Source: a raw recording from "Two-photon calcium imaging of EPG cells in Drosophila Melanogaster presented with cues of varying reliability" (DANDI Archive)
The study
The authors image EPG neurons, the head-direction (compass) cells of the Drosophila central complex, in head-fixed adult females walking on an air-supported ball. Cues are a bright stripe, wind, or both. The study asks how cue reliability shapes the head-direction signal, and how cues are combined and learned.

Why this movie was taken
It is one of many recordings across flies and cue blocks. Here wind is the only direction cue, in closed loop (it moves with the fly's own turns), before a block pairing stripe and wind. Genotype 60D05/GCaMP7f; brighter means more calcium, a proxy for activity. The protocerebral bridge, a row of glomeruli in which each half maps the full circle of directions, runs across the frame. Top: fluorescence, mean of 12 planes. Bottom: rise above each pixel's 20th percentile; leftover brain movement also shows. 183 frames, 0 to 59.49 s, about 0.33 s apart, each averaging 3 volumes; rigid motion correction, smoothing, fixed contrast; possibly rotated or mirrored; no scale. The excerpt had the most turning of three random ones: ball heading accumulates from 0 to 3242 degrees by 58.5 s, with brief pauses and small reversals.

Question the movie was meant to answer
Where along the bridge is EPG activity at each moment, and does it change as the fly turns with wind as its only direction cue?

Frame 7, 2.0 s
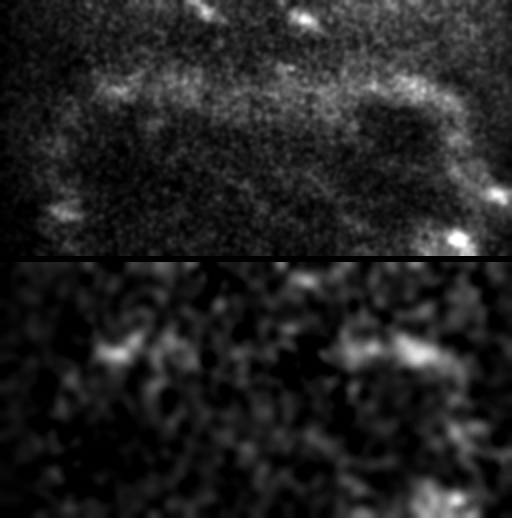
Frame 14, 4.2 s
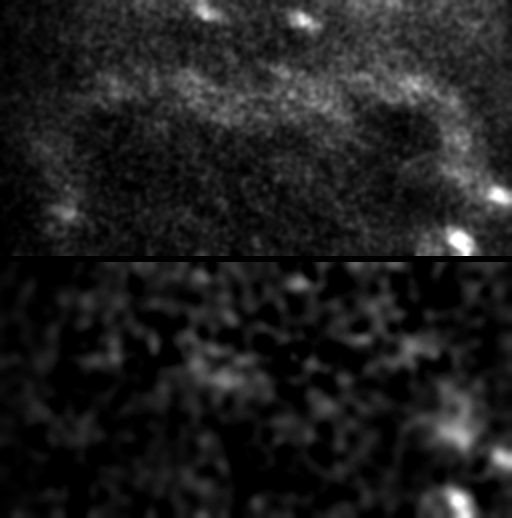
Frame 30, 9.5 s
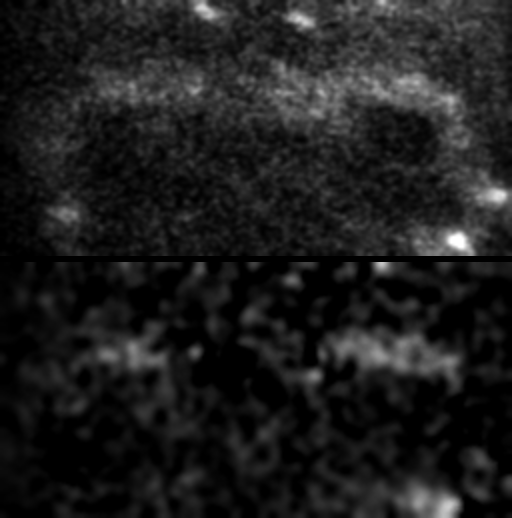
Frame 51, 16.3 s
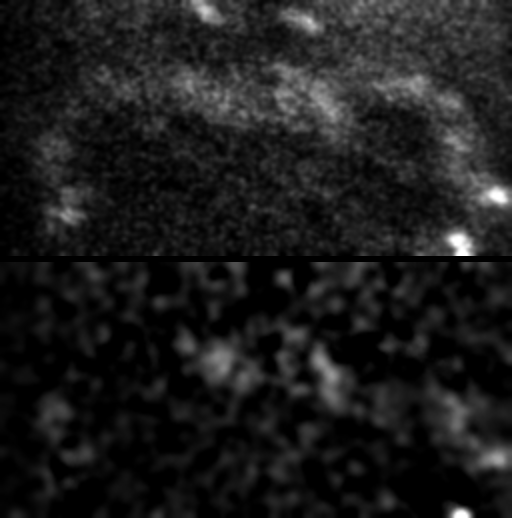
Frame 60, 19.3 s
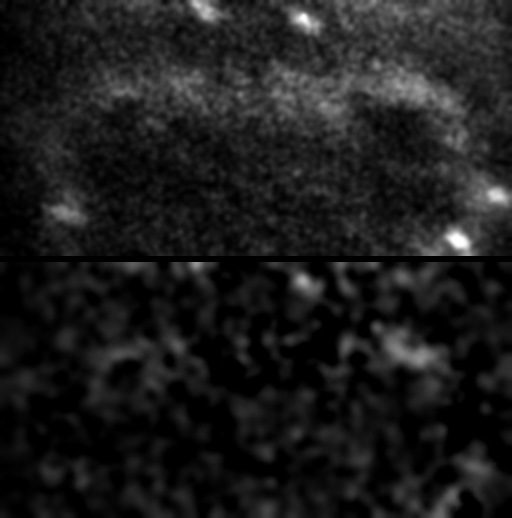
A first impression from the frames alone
The EPG bump may swing out and back about once per body rotation: locked to heading, but with no net lap. Seen: clear mid-half or shoulder bumps recur near 2.0, 10.1, 20.6, 26.5, 32.0, 39.2, 46.7, 52.3 and 55.9 s. Between them activity lies at the arm, the seam or the medial end, near 4.9, 16.3, 29.1, 34 to 37, 41.8 to 45, 50.0 and 53 s. That is about nine visits in about nine ball rotations (my count). The notes treat against-tracking shifts (3.3 to 4.2, 39.6 to 41.8, 47.1 to 50.0, 52.3 to 53.6 s) as errors, but they could be return strokes of a heading-to-position map that does not wind round the circle. This would explain why place depends on heading while one-for-one locking is low. Established: wind direction is sensed through deflection of the two antennae. Inference: if this wind input separates some directions but confuses others, such as front and rear, the bump would be pulled between two places as the fly rotates. Against it: the movements near 20.6 to 21.9, 26.5 to 27.8 and 56 to 57.5 s carry on in the tracking direction instead of returning, and one backward lap was inferred before 19.3 s.

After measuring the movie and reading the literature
Wind compass wobbles instead of circling
In one minute from one fly with only wind to go by, about nine body turns in the same direction did not carry the brain's compass signal round its circle on balance, although where the signal sat still depended on which way the fly faced.

Compass neurons carry a bump of activity that should circle once, in the opposite sense, for each body turn. I decoded its position from the two leading components (84% of the profile variance); the two halves of the bridge, decoded separately, agree at R=0.95.

What I could not test comes first. The wind angle, the nozzle position, the rest of the block and a no-cue block were unavailable, so nothing here shows that wind is the cause, and the antennal explanation is untested. The sample is one fly, one minute, nine rotations.

Seen: the fly turned 3225 deg and the bump's net displacement stayed under one lap in every smoothed decode (-205 to +188 deg); only the unsmoothed trace gave more (516 deg). A simulated tracking bump with calcium decay up to 1 s, frame averaging and matched noise still wound at least 2781 of 3211 deg, so averaging does not explain this. The bump's place nevertheless depended on heading: no time-shifted control matched it, equal weighting of laps gave p=0.0002, and no single lap carries it. For headings 90-270 the bump was mid-half in 31 of 34 lap-bins; for the other headings it was near the seam in only 15 of 36.

So the no-lap and heading-dependence parts of the reader's observation stand, and "out and back once per rotation" is loose: 8 to 11 mid-half entries in nine laps depending on the window, six laps returning against tracking, and backward strokes spread over headings. My earlier idea of two fixed places is not supported: phases show no two-place clustering.

The cause is open. A heading-linked pull that is not the tracking map predicts the next second better than controls, and a tracking pull does not. But the non-winding fit transfers poorly between halves, and windings -1 and +1 tie with equal lap weights. Lag with shortest-way recovery is about as likely: this fly's bump also slips and strokes backwards with a stripe. Turn speed varies with heading; within slow and within fast frames heading still matters, weakly (p=0.03 and 0.02). The clip was also chosen for most turning.

It repeats in 0 of 5 other movies; the three that could test it show normal tracking. The source paper reports that flies differ in how well a cue is encoded, so poor wind tracking in one fly is expected; what I read does not describe this shape. Airflow neurons with two preferred directions are known (PMC7793622). Two key earlier papers were closed to me.

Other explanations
1. Lag plus shortest-way recovery: weak cue, fast turning, the bump falls over half a turn behind and catches up backwards. For: this fly's stripe clip has three backward strokes of 68-160 deg while still locked at -1, and with equal lap weights -1 locking in the wind clip beats shifted laps too (0.35, p=0.005). Against: the fitted -1 pull is no better than time-shifted controls. About 35%.

2. Turn speed, not heading: the fly turns at about 120 deg/s for headings 90-225 and 44 deg/s after 225. Speed alone beats shifted controls for place (0.43 versus 0.27, p=0.006) but less than heading (0.57). Heading still matters within slow frames (0.51 versus 0.35, p=0.03) and within fast frames (0.57 versus 0.50, p=0.02), though weakly. About 15% as the whole cause; a contribution is likely.

3. Nozzle not where the ball heading says (wrong sign, lost steps). For: raw lock is better at +1 (0.40) than -1 (0.24). Against: that difference vanishes with equal lap weights; the nozzle can turn through 360 deg and takes about 0.4 s for 120 deg. Not testable here. About 10%.

4. Projection, averaging or excerpting. A simulated bump that tracks heading, passed through calcium decay of 0.2-1 s, nine sub-steps averaged per frame, noise matched to the clip and the same decoder, still winds at least 2781 of 3211 deg (at 2 s decay at least 1945), with lock 0.71-0.92, so averaging does not remove nine laps. The mean over 12 planes could blur the bump but the halves agree. Residual shift is at most 0.8 px; R2 with bump phase is 0.115 (dy), 0.013 (dx), 0.074 (whole frame) and 0.34 for background under the bridge, which I cannot explain fully. Excerpting matters: the clip was chosen for most turning, which favours failure of tracking, and the rest of the block is unseen. About 5%.

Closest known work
Nearest opened: PMC12321575, same dataset; same: some flies' bumps follow one cue poorly, read out as low offset consistency; its inverted-gain test has bumps moving against the fly's rotation, but with the visual cue deliberately reversed. Left as new: only the shape of the failure in one fly (no net lap over nine rotations with place still dependent on heading). PMC7793622 (opened, passages): ventral P-FN airflow neurons are not a map but two preferred directions 45 deg to each side; single cells, open loop, no bump. PMC5440168 (not opened, abstract only): angular-velocity neurons. Okubo et al. 2020 (wind compass) was not found in the open collection and Kim et al. 2019 (PMC8115876) could not be opened, so either may already show this.

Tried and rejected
Two-place clustering: not supported. Ordinary tracking pull with fixed offset: no better than shifted controls. Stationary bump (winding 0, no curvature): cross-validated -0.11. Clean winding +1 (mirror) map: best raw lock but tied with -1 at equal lap weights. Two-peaked -1 pull: no clear gain (0.579). Decoder failure: the decoder finds -1 locking in three other movies and recovers a simulated nine-lap bump.

